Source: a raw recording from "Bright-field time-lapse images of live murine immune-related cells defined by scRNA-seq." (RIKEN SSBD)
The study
The depositors filmed single live mouse cells in bright field, then isolated each with an automated cell picker and profiled it by single-cell RNA sequencing, which gave its type. One set covers three cell lines (T cell, leukemia, hematopoietic progenitor), the other primary blood mononuclear cells. This cell was assigned to the leukemia line; that the lines were imaged as a mixture is inferred from the file name.

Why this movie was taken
It is one of many recordings pairing a cell's appearance over time with its sequenced type, and was not chosen for any event. No treatment, stimulus or control is recorded; medium, temperature and substrate are unknown. Greyscale transmitted light, one focal plane, Nikon Ti2-E, 20x objective; brightness is optical contrast and depends on focus, with no reporter. 30 frames, 1 min apart, 0 to 29 min. The 32 x 32 µm crop (0.08 µm per pixel as shown, enlarged 4x) appears re-centred on the cell in each frame, so travel cannot be read and surrounding objects may shift. Contrast is fixed; no frames were dropped or averaged.

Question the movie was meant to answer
What do the outline, surface and internal texture of this cell look like over 29 min, and do they change?

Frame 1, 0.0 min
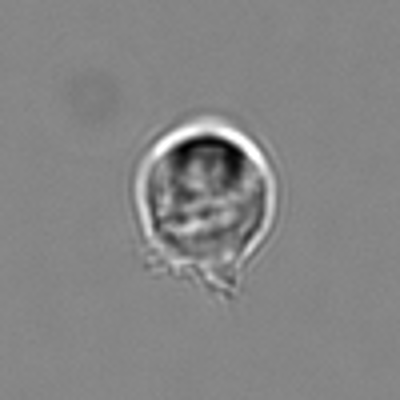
This is a single living mouse leukemia cell, identified afterwards by its RNA. Blood-lineage cells of this kind usually grow loosely attached or in suspension. Their shape is set by the actomyosin cortex under the membrane, which pulls the cell round, while local actin polymerisation or breaks in cortical attachment push out ruffles, spikes or blebs. A large nucleus typically fills much of the cell, with mitochondria and vesicles packed around it. With no stimulus applied, the recording asks how much this cell remodels its surface and interior on its own over half an hour.

At the start the cell is intact and already polarised. Its body, about 11 µm wide, keeps a smooth, taut contour over most of its circumference, as expected of a cortex under tension, and tapers to one pole. There the membrane is thrown into a ragged fringe and a pointed projection, probably actin-based ruffles or folds. This pole could be a protruding front or a trailing, uropod-like tail; one frame cannot say which, and adhering debris might contribute. The cytoplasm is coarsely textured, consistent with organelles and nuclear folds, but no nuclear boundary can be drawn. A dark cap lies beneath the bright edge opposite the fringe. It is probably optical rather than a defined organelle, but round T and progenitor cells filmed in the same study lack a steady one-sided cap, so it more likely marks a thicker or raised side of this cell than a general effect of roundness.

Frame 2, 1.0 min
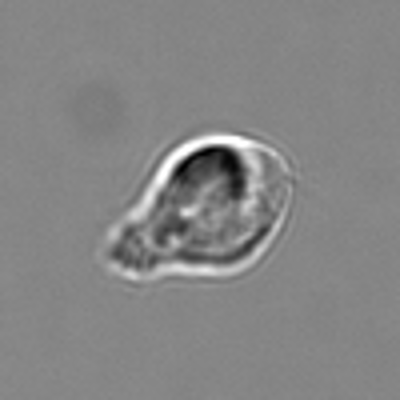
The cell has repolarised within a minute, going from a nearly round body to a "hand-mirror" shape about 16-17 µm long, which shows that its cortex can be rebuilt very quickly. At one end it has drawn out a blunt knob, 4-5 µm across and filled with granular cytoplasm behind a slight neck. At the other it has spread a smooth, low-contrast margin largely free of coarse organelles, beyond the dark edge of the thick body.

In migrating leukocytes, this pairing usually means an actin-driven lamella or broad bleb at the front and a myosin-contracted uropod carrying organelles at the rear. That is one reading here and would make the earlier ragged pole a tail, but a narrow granular lobe can also be a protrusion. Relative to a faint out-of-focus speck beside the cell, its centre shifted only about 1 µm, so the shape changed with little travel, provided the speck is a fixed reference. The fringe may have been gathered into the knob, although the cell could also have turned, and one-minute sampling cannot trace it. The reshaped body has a continuous outline, with no sign of rupture.

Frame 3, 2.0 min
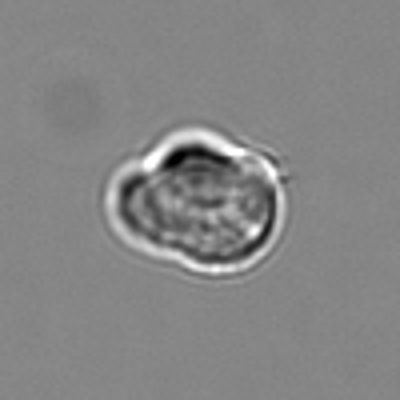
The cell has given up its elongated form and pulled back into a compact, lobed body about 14 µm long, so the polarity of a minute ago was not stable. The narrow granular knob is gone. In its place that end carries a broad, smooth-edged lobe, set off from the main body by a shallow indentation on each side. At the opposite end the smooth margin has mostly withdrawn, leaving a small thin remnant and a short, fine spike that could be a retraction fibre or a filopodium.

Actomyosin contraction probably drew the knob in. The lobe could be its contents rounding up, or a new bleb-like bulge pushed out by cortical pressure between stiffer bands of cortex. Coarse texture now reaches closer to both ends, which fits organelles moving with the flowing cytoplasm, though tilting or refocusing could contribute. The knob's rapid loss weakens my earlier uropod reading: front and rear are not yet established.

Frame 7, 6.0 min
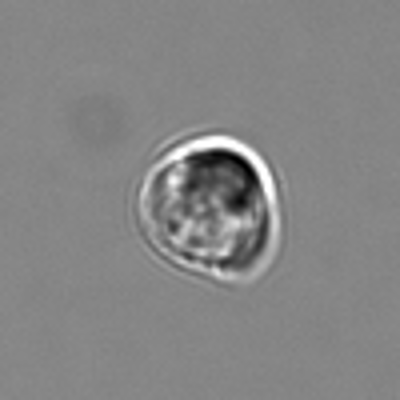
The cell has withdrawn its lobe and stayed compact, about 11-12 µm across, while continuing to remodel its edge. Most of the shortening was over by 3 min, probably because cortical contraction pulled the lobe's contents back into the body. A ragged tuft then remained on that side, perhaps folds or retraction fibres of surplus membrane. By 4 min the opposite flank carried a pale crescent outside the dark edge of the body. This could be a shallow bleb, with membrane lifted off its cortex, or a thin actin-driven margin. It was no longer distinct at 5 min, and the cell now has one flattened side ending in a blunt, low-contrast corner.

Activity at changing sites suggests brief local protrusions without a settled front. The dark cap swung about 30° around the body between 4 and 5 min, so it is not fixed by the illumination and the cell has probably turned or tilted. The ragged sites shifted around the edge in the opposite sense over the same minutes, so simple turning of one active region cannot explain them all. The coarse interior reshuffles with each shape, but focus and tilt contribute.

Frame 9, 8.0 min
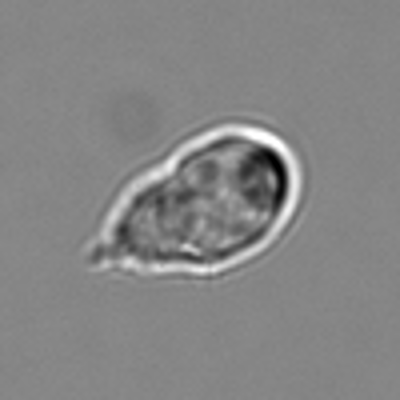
The cell has polarised again, and the change took no more than a minute. At 7 min it had absorbed the blunt corner and rounded to about 11 µm, leaving only a tiny spike near that site, as expected if cortical tension evened out around the surface. By 8 min it is a tapered body about 18 µm long including its tip, with a smooth, broad end and a narrow end carrying a ragged tuft.

This resembles the hand-mirror form at 1 min, with the narrow end pointing almost the same way, so the cell appears to return to one axis after a compact phase. Measured from the faint background speck, the narrow end moved out about 7 µm while the broad end drew back only about 1 µm. If the speck is fixed, the cell has pushed out or spread its narrow end rather than dragged a uropod behind an advancing broad front. Cortical pressure or actin polymerisation could drive this, and the shallow waist on one flank may mark a tighter band of cortex.

The outline now covers about 30% more area, the interior looks more even and the dark cap has narrowed toward a rim, consistent with a flatter body, though focus may contribute. The rounded dark patches in the broad end might be nucleoli or vacuoles.

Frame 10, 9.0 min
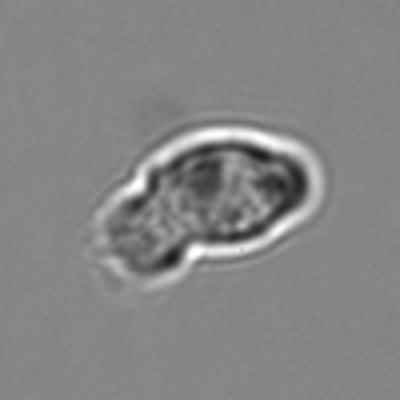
The cell has stayed elongated, about 18 µm, but has reorganised its narrow end from a taper into a broad, blunt lobe joined to the body by a neck. The shallow waist on one flank is now a sharper notch, with a second notch on the opposite flank. This supports a band of tighter cortex there, probably contracting actomyosin.

Granular cytoplasm continues through the neck, so the lobe is an open part of the cell. Pressure from the contracting body probably drove contents into it where the cortex was weaker, much as suggested for the lobe at 2 min. The compact tuft has become a faint, irregular fringe, perhaps because filling the lobe unfolded its surplus membrane. Filling of an end that had just been pushed out suits a protrusion better than a contracted tail, although a tail can also swell. The opposite end has narrowed, so the whole body is being reshaped.

A neck could suggest division, but without visible chromosomes or a cleavage sequence, transient constriction is likelier. The dark patches have rearranged, so their identity remains open.

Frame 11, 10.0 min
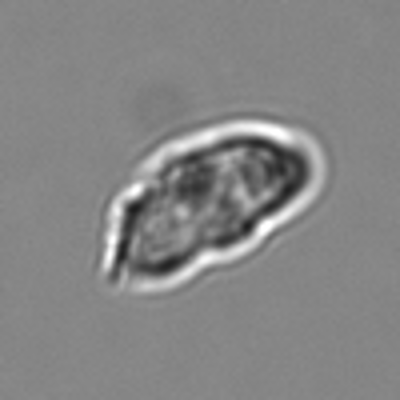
The cell has stayed elongated, about 19 µm, but is evening out into a more uniform cylinder as the constriction relaxes. The notch on one flank is now a shallow dip and the neck is slightly wider, while the main body has slimmed, so cytoplasm has probably shifted into the former lobe. This argues against division, where a furrow would normally deepen. A second, slight indentation has appeared on the same flank, closer to the smooth end. It may be a new band of cortical contraction or part of the old one spreading; one minute between frames cannot separate these.

The lobe's faint fringe has given way to a straight, sharp face about 6 µm long, ending in a small point. Membrane there may have been pulled taut or folded into a sheet seen edge-on, perhaps held at the point by an attachment, although focus could sharpen it.

Two dark patches keep roughly their positions, hinting at real internal structures, possibly nuclear, though their identity is unresolved.

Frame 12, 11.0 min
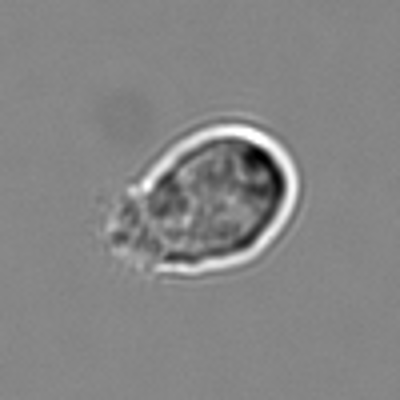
The cell has shortened from about 19 to 15-16 µm and widened into a pear shape, probably as cortical tension pulled the cylinder back toward a sphere. Relative to the background speck, nearly all of this shortening came from the narrow end, which drew in by about 4-5 µm while the broad end held still. The flank indentations have nearly smoothed out, leaving only a shallow dent near the narrow end, so those constrictions were transient and division now looks still less likely. The deep dark cap has returned at the broad end, as expected if that end became thicker or rose out of focus.

The straight face has given way to a ragged, granular tuft about 5-6 µm across. It could be actin ruffling or surplus membrane crumpling as the cell contracts. Other cells of this leukemia line filmed in the study carry similar fringes opposite a steadier, dark knob or stalk, which favours an active, ruffling end here over a passive uropod. The same end has stayed irregular since 8 min, so this polarity is outlasting the earlier ones. The tuft lacks a clear outline, but the body's strong, smooth rim gives no sign of lysis.

The dark patches cannot be matched confidently, weakening my suggestion of stable internal structures.

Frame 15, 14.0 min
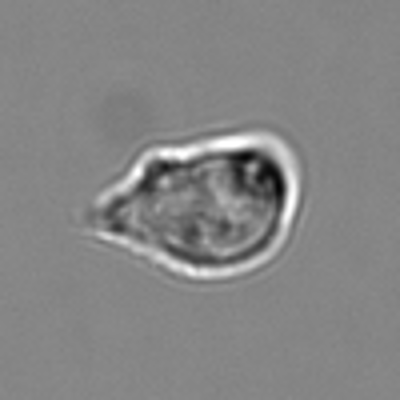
The cell is keeping its polarity while repeatedly rebuilding its narrow end. By 12 min the ragged tuft had been gathered into a short, straight-edged margin between two corners, one ending in a small dense point. Fine lines beside that margin suggest folded membrane. At 13 min the end lengthened again with a frayed edge, and by 14 min it has narrowed to a fine tip, making the cell about 17 µm long. Alternating protrusion and actomyosin contraction probably reshape this end, with membrane folding and unfolding as it moves. The broad, smooth end has persisted since 8 min and has kept within about 1 µm of the same place relative to the background speck, so it behaves as the steady end of the cell rather than an advancing front. An attachment there would explain this, but none is visible.

A round, dark spot about 2 µm across, ringed by a pale line, appeared near one flank at 13 min. It may be a vacuole or macropinosome, or a refractive surface fold; by 14 min only a diffuse dark patch lies beneath a shoulder there. A curved contour inside the broad end could be the nuclear edge, but optical fringes look similar.

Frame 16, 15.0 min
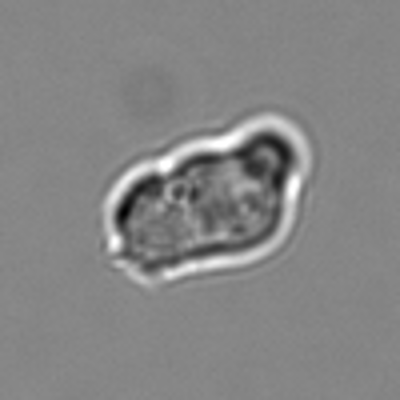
The cell has filled its narrow end and raised a bulge at its broad end within a minute, while staying about 17 µm long. Its outline grew by roughly a tenth in area, more likely flattening or redistribution of cytoplasm than true growth. The fine tip at the narrow end has filled into a broad, blunt lobe, with only a short, offset fold of margin left at its corner. A shallow dent marks the lobe's boundary on one flank. The broad end, smooth since 8 min, now carries a rounded bulge 4-5 µm across. Its smooth outline best fits a bleb driven by cortical pressure, though an actin-driven lobe is possible, and drawing-in of the shoulder beside it may have made it stand out.

Relative to the background speck, the narrow end advanced about 2 µm and the broad end did not, so the bulge has not carried the cell forward. Pressure released at two weak ends fits this better than a front and a tail.

Two dark spots, each about 1 µm, one with a pale ring, lie beneath the flank dent. They could be vacuoles or membrane folded in by the constriction, and may relate to the 13 min spot. The curved contour suggested as a nuclear edge is no longer distinct, weakening that reading.

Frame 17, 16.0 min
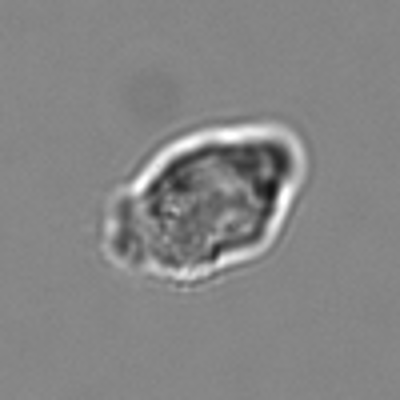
The cell has pulled the contents of its narrow-end lobe back into a shorter, more compact body, leaving a thin, rumpled flap about 6 µm across and 2-3 µm deep. The flap's weak edge contrast suggests little thickness. It could be surplus membrane left as cortical contraction drove cytoplasm out, or an actin ruffle like those other cells of this line carry at one end. The narrow end has now alternated between filled lobe and crumpled fringe several times, which favours cycles of filling and emptying over a steadily contracted uropod.

At the opposite end, the bulge has merged into a blunt, angular tip as the indentation beside it filled out. Reversal within a minute or so fits a bleb, which in other cells expands for about 10-30 s and is retracted over 1-2 min (PMC4632591), although filling of the flank rather than retraction may have erased it here.

The old flank dent is gone. The other flank has a small, sharp step, beyond which the margin is rough as far as the flap, so the folded surface probably extends along that side. The paired dark spots are no longer distinct, weakening the idea of stable vacuoles.

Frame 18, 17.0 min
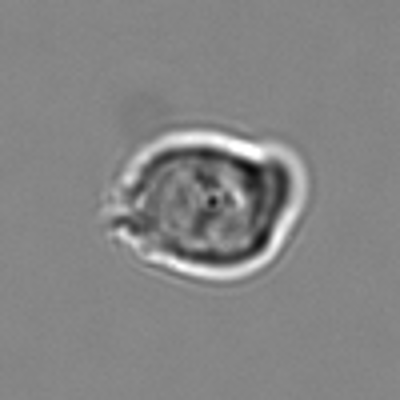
The cell has pushed a smooth, rounded cap out of its broad end, and this is the best evidence so far for blebbing there. The cap is about 6-8 µm across and only 2-3 µm deep, with a sharp notch at one shoulder and a gentler dent at the other. A dark arc inside it continues the curve of the main body, as expected if membrane lifted off and the old cortex stayed behind. Overlapping edges of a thick body could also produce such an arc. A bulge or cap at this end twice within three minutes suggests a locally weak cortex or attachment.

The body has meanwhile become rounder, and the flank step and rough margin have smoothed out. The flap has shrunk to a frayed, forked tuft about 2-3 µm across, and this end drew in by about 2 µm relative to the background speck, so contraction is probably gathering it. The cap has moved the broad end out by less than 1 µm, so blebbing is not yet producing travel in that direction.

A dark spot about 1 µm wide, ringed by a pale line, now lies centrally. It may be a vacuole or granule, but focus could have revealed it.

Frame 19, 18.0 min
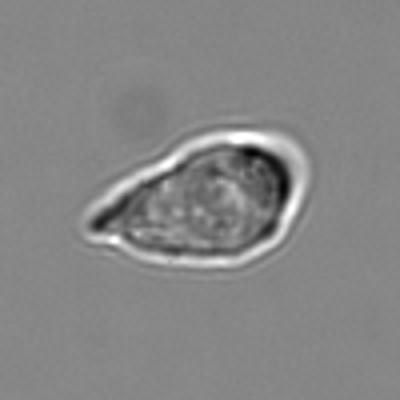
The cell has gone from a plump body back to a smooth teardrop about 18 µm long, lengthening by about 2 µm as it narrowed, so it probably redistributed its contents. The cap at the broad end no longer stands apart: its shoulder notch has filled out and the inner arc has gone. A new cortex may have formed under the bleb while the old one was dismantled, as proposed for blebs in other amoeboid cells (PMC12699424), letting the body's contents flow in, but retraction would also erase the boundary. Fine granules near this end fit inflow without proving it.

At the other pole, the frayed tuft has become a smooth, solid tip set off by a small step on one flank. Relative to the background speck this end moved out by 1-2 µm, so its membrane was probably drawn taut or unfolded as the end extended, by protrusion or a tether. A bleb at one end and a taper at the other would suit a leukocyte-like front and tail, but most of the cell's length changes since 7 min have come from the narrow end.

The central dark spot has vanished, so a lasting vacuole is less likely. A pale curve in the broad half could be a nuclear edge, or an optical fringe.

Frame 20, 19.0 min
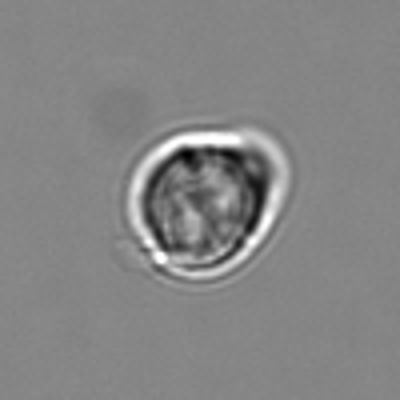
The cell has collapsed its teardrop into a nearly round body within a minute, shortening from about 18 to 13-14 µm, its first return to so compact a shape since 7 min. Relative to the background speck the narrow end drew in by about 4 µm while the broad end stayed put, so the cell pulled its narrow end into a stationary body. Cortical actomyosin tension probably did this, though release of a tether at the tip could cause similar recoil. The projected area shrank by about a tenth while the outline stayed continuous, so the cell most likely became thicker rather than losing volume.

The polarity axis has not been fully erased. At the former narrow end, a dense point and a faint flap 2-3 µm across remain, probably membrane left as cytoplasm withdrew. Near the broad end, a shallow cap lies outside a dark arc continuing the body's curve, which suggests another bleb at this region, although rounding and overlapping edges could mimic it.

The interior looks coarser, as expected of a thicker cell, and the pale curve from 18 min cannot be matched, so a nuclear edge remains unproven.

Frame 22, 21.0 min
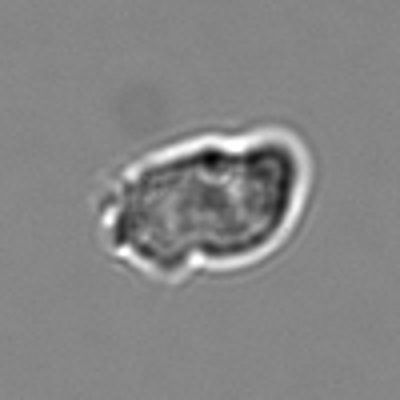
The cell has re-extended along its old axis straight after rounding up, so the axis survived the near-collapse at 19 min. By 20 min the end that had kept the dense point and flap was a taper carrying a smooth, solid finger about 2 µm wide and 4 µm long. Relative to the background speck this end had moved out by almost 4 µm with no movement of the broad end, so the finger was pushed or pulled outward rather than left behind by a departing body. A finger this thick is more likely filled with cytoplasm than a single filopodium. The cap at the other end had merged into a smooth contour.

By 21 min the finger is gone and this end has filled into a broad lobe, leaving a small ragged tuft. A sharp notch on one flank and a shallow dent opposite suggest that contracting cortex again girdles the cell, about 17 µm long, and pushes contents into the lobe. The finger was probably absorbed, though it could have folded or tilted out of focus. The end's return supports lasting polarity, and its refilling again fits a cyclically protruding end better than a stable uropod.

A dark spot with a pale crescent lies near the shallow dent, much as at 15 min, slightly favouring folded surface over a vacuole.

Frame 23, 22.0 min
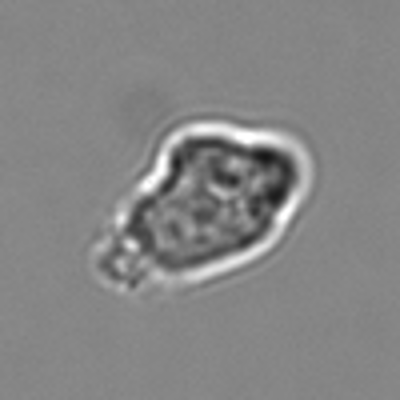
The cell has emptied the lobe at its narrow end again and carries a granular tuft about 4 µm across there, so another filling-and-emptying cycle took about a minute. Cortical contraction probably drove the cytoplasm back into the body while surplus membrane crumpled at the pole, though a cluster of small blebs or fresh actin ruffles would look similar. The tuft reaches nearly 2 µm farther out than the lobe did, relative to the background speck, which favours some active protrusion over crumpling alone. Including the tuft, the cell is now about 19 µm long.

The sharp notch at 21 min has smoothed into a straight flank, while the opposite flank now has a shoulder with a concave stretch leading to the tuft. Constriction has therefore shifted toward the narrow end, as a moving contractile band would produce, although rolling could also swap the flanks.

The dark spot and its pale crescent appear to persist, but now lie deeper, clear of the dark rim. If they are the same structure, this favours a vacuole or macropinosome over the surface fold I preferred at 21 min, though a focus change could also separate the spot from the edge.

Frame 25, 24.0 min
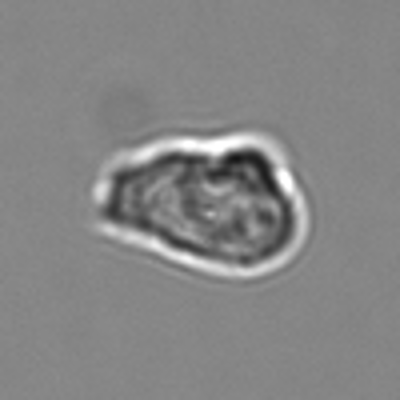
The cell has kept its narrow, irregular pole but redirected its broad end, so it is probably reorienting its axis. At 23 min it became angular and about 17 µm long, with two bulges at the broad side separated by a concave flank. By 24 min that concavity had largely filled out: the newer bulge is now the rounded end and the older one a dark-rimmed shoulder. Pressure-driven flow into a second weak cortical site would explain this, as would actin-driven spreading. Rotation of the whole cell may contribute to the altered axis, which has swung by about 30°.

Meanwhile the tuft was drawn into a dense tip, then replaced by a blunt face about 3-4 µm wide, consistent with refilling but without the clear neck seen at 21 min.

A dark, pale-edged spot has stayed near the same shallow flank dent since 21 min, lying fully ringed at 23 min and close to the rim at 24 min. Its persistence argues against a passing focus effect, but its link to the dent puts an infolded surface back alongside a vacuole.

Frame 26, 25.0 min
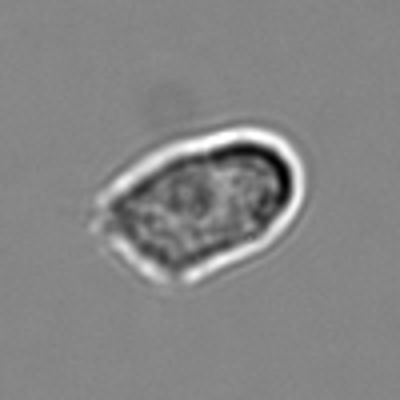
The cell has merged its two broad-end bulges into one smooth dome, so the redirection I described at 24 min was not sustained. The newer bulge has largely been drawn in and its flank is straighter, probably because cortical tension evened out across this end, though rotation of the whole cell could contribute. Against the background speck the cell's centre also moved between 3 and 4 µm toward its narrow end, the largest such step so far, with the broad end drawing back by 2-3 µm. A short slide of the cell would explain this, but so would movement of the speck or the field. The deeper dark cap suits a thicker or raised dome.

The narrow end has broadened into an oblique face about 6 µm wide, between a small frayed tuft and a new angular corner. Refilling with cytoplasm, with membrane pulled straight between two held or stiff points, would explain this. The bright rim is interrupted at the corner, but the interior shows no outflow or collapse, so an optical gap at a sharp fold is likelier than rupture.

The shallow dent has almost flattened, and the pale-edged dark spot beneath it has gone too. Their joint loss favours an infolded surface over the vacuole considered earlier, although focus may have hidden the spot.

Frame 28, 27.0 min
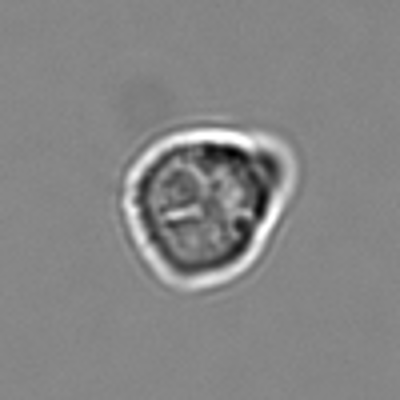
The cell has rounded up again, this time leaving no distinct narrow end. At 26 min it was still a taper about 18 µm long, with a faint 1-2 µm knob at the narrow tip and a fine, straight line crossing the body just behind it, probably a membrane crease. The rim was continuous where it had been interrupted at 25 min, supporting an optical gap over rupture.

By 27 min it is about 13-14 µm across. The narrow end drew in by about 4 µm relative to the background speck while the broad end hardly moved, as at 19 min. Cortical contraction probably pulled it in, and the new bright, dark-edged bar about 3 µm long inside could be membrane folded inward, or the narrow end tucked over or under the body.

At the broad end, a rounded bulge about 4 µm wide and 2-3 µm deep lies outside a dark arc continuing the body's curve, best explained as a bleb driven out by contraction.

A roughly 3 µm dark patch, plausibly followed since 25 min, is now round and pale-edged. It might be a nuclear feature or a vacuole, or a surface fold.

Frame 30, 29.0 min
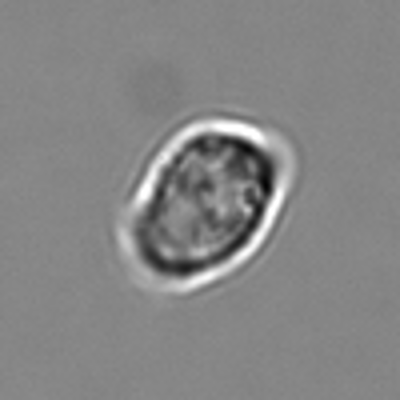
The cell has re-extended its narrow end and then refilled it, so the rounding at 27 min did not erase its polarity, although the narrow end had swung by 20-30° from its direction at 26 min. By 28 min the cell was a taper about 16-17 µm long with a ragged, forked tip. The bright internal bar had gone, as expected if it was a membrane fold or the narrow end tucked over or under the body and since released, though focus could also hide it.

The bleb at the other end still stood out at 28 min, with the dark arc at its base. By 29 min the cell is a smooth oval, about 15-16 by 11 µm. The bleb has merged into the contour and the narrow end has filled out, leaving faint margins at both ends. Cytoplasm probably flowed back as cortical tension evened out.

The 3 µm patch can no longer be matched, which disfavours a stable vacuole. The movie ends with an intact cell that repeatedly remodelled without dividing or lysing. Over the whole recording its centre moved only about 4-5 µm relative to the background speck, toward the narrow end. If the speck is fixed, this cell has been extending and retracting one end nearly on the spot, not migrating toward its broad end.

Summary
This leukemia cell repeatedly changed shape while staying intact. Its cortex probably works as a contractile actomyosin shell: tension rounds the body and presses on the cytoplasm, which bulges out where the cortex or its membrane attachment is weak. Membrane folds or ruffles where cytoplasm withdraws.

From 0 to 7 min the cell alternated between a compact body about 11 µm wide and brief elongated forms, one of which, at 1 min, already lay along the later axis. From 8 min it mostly kept one broad, smooth end and one narrow, irregular end, reaching about 18-19 µm. The narrow end filled into a lobe at 9, 15 and 21 min, with flank indentations marking its base, and became ragged or crumpled at 11, 16 and 22 min. Bulges or bleb-like caps appeared at the broad end at 15, 17, 19 and 27-28 min. Relative to a faint out-of-focus speck beside the cell, the broad end typically moved about 0.3 µm per minute and the narrow end about 1.6 µm, with single steps of 4-7 µm, so most lengthening and shortening happened at the narrow end. The cell nearly rounded at 19 and 27 min, re-extended each time, and ended as a smooth oval. It did not divide or lyse.

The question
The movie answers clearly for outline and surface: both change markedly, often within a minute. The outline runs from nearly round (7, 19, 27 min) to elongated and notched (9, 21 min) and finally oval (29 min). The surface is smooth over most of the body, while the narrow pole alternates between ragged fringe, thin flap and filled lobe (0, 16, 21 min). Three other cells of this line were just as changeable, whereas one T cell and one progenitor cell stayed nearly round at the times sampled, so such remodelling is not common to all cells filmed this way.

It answers only partly for internal texture. The interior stays granular and its pattern rearranges, but thickness, tilt and focus alter contrast too. No nucleus or lasting vacuole could be identified. A dark cap marks one side, turning with the cell in the first minutes and then staying at the broad end; it is probably a thicker or raised region. Travel is only partly readable: relative to the speck the cell's centre moved about 4-5 µm in 29 min, far below the more than 10 µm/min reported for migratory immune cells (PMC11520405), but the speck's own steadiness is unproven. One untreated cell cannot define its type.

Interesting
1. The narrow end does most of the moving and may be a protrusive, ruffling front rather than a uropod-like tail. It filled, emptied, extended and retracted repeatedly while the broad end stayed nearly still. In the three other leukemia cells, ragged fringes likewise lie opposite a steadier dark knob or stalk. I am fairly confident about which end moves, less so about calling it a front. Stain a uropod marker such as CD50 and a leading-edge marker such as CXCR4, which separate in polarised leukemia cells (PMC7010256), and track the uncropped cell.

2. The polarity apparently survives near-rounding at 19 and 27 min. A lasting cortical mark, or attachment of the steady broad end, could preserve it; a tether at the narrow tip fits less well, because that end moved outward while the body stayed. My confidence is moderate, because rotation could mislead and the axis swung at 24 and 28 min. Label ezrin and actin, and compare adhesive with non-adhesive surfaces.

3. Caps outside a dark arc recur at the broad end (17, 19, 27-28 min), suggesting blebs at a weak cortical site that do not carry the cell forward. My confidence is moderate, as overlapping edges could mimic the arc. Fast membrane and actin imaging should show membrane lifting before actin arrives; blebbistatin should suppress blebs, whereas Arp2/3 inhibition should suppress branched-actin ruffles at the narrow end.

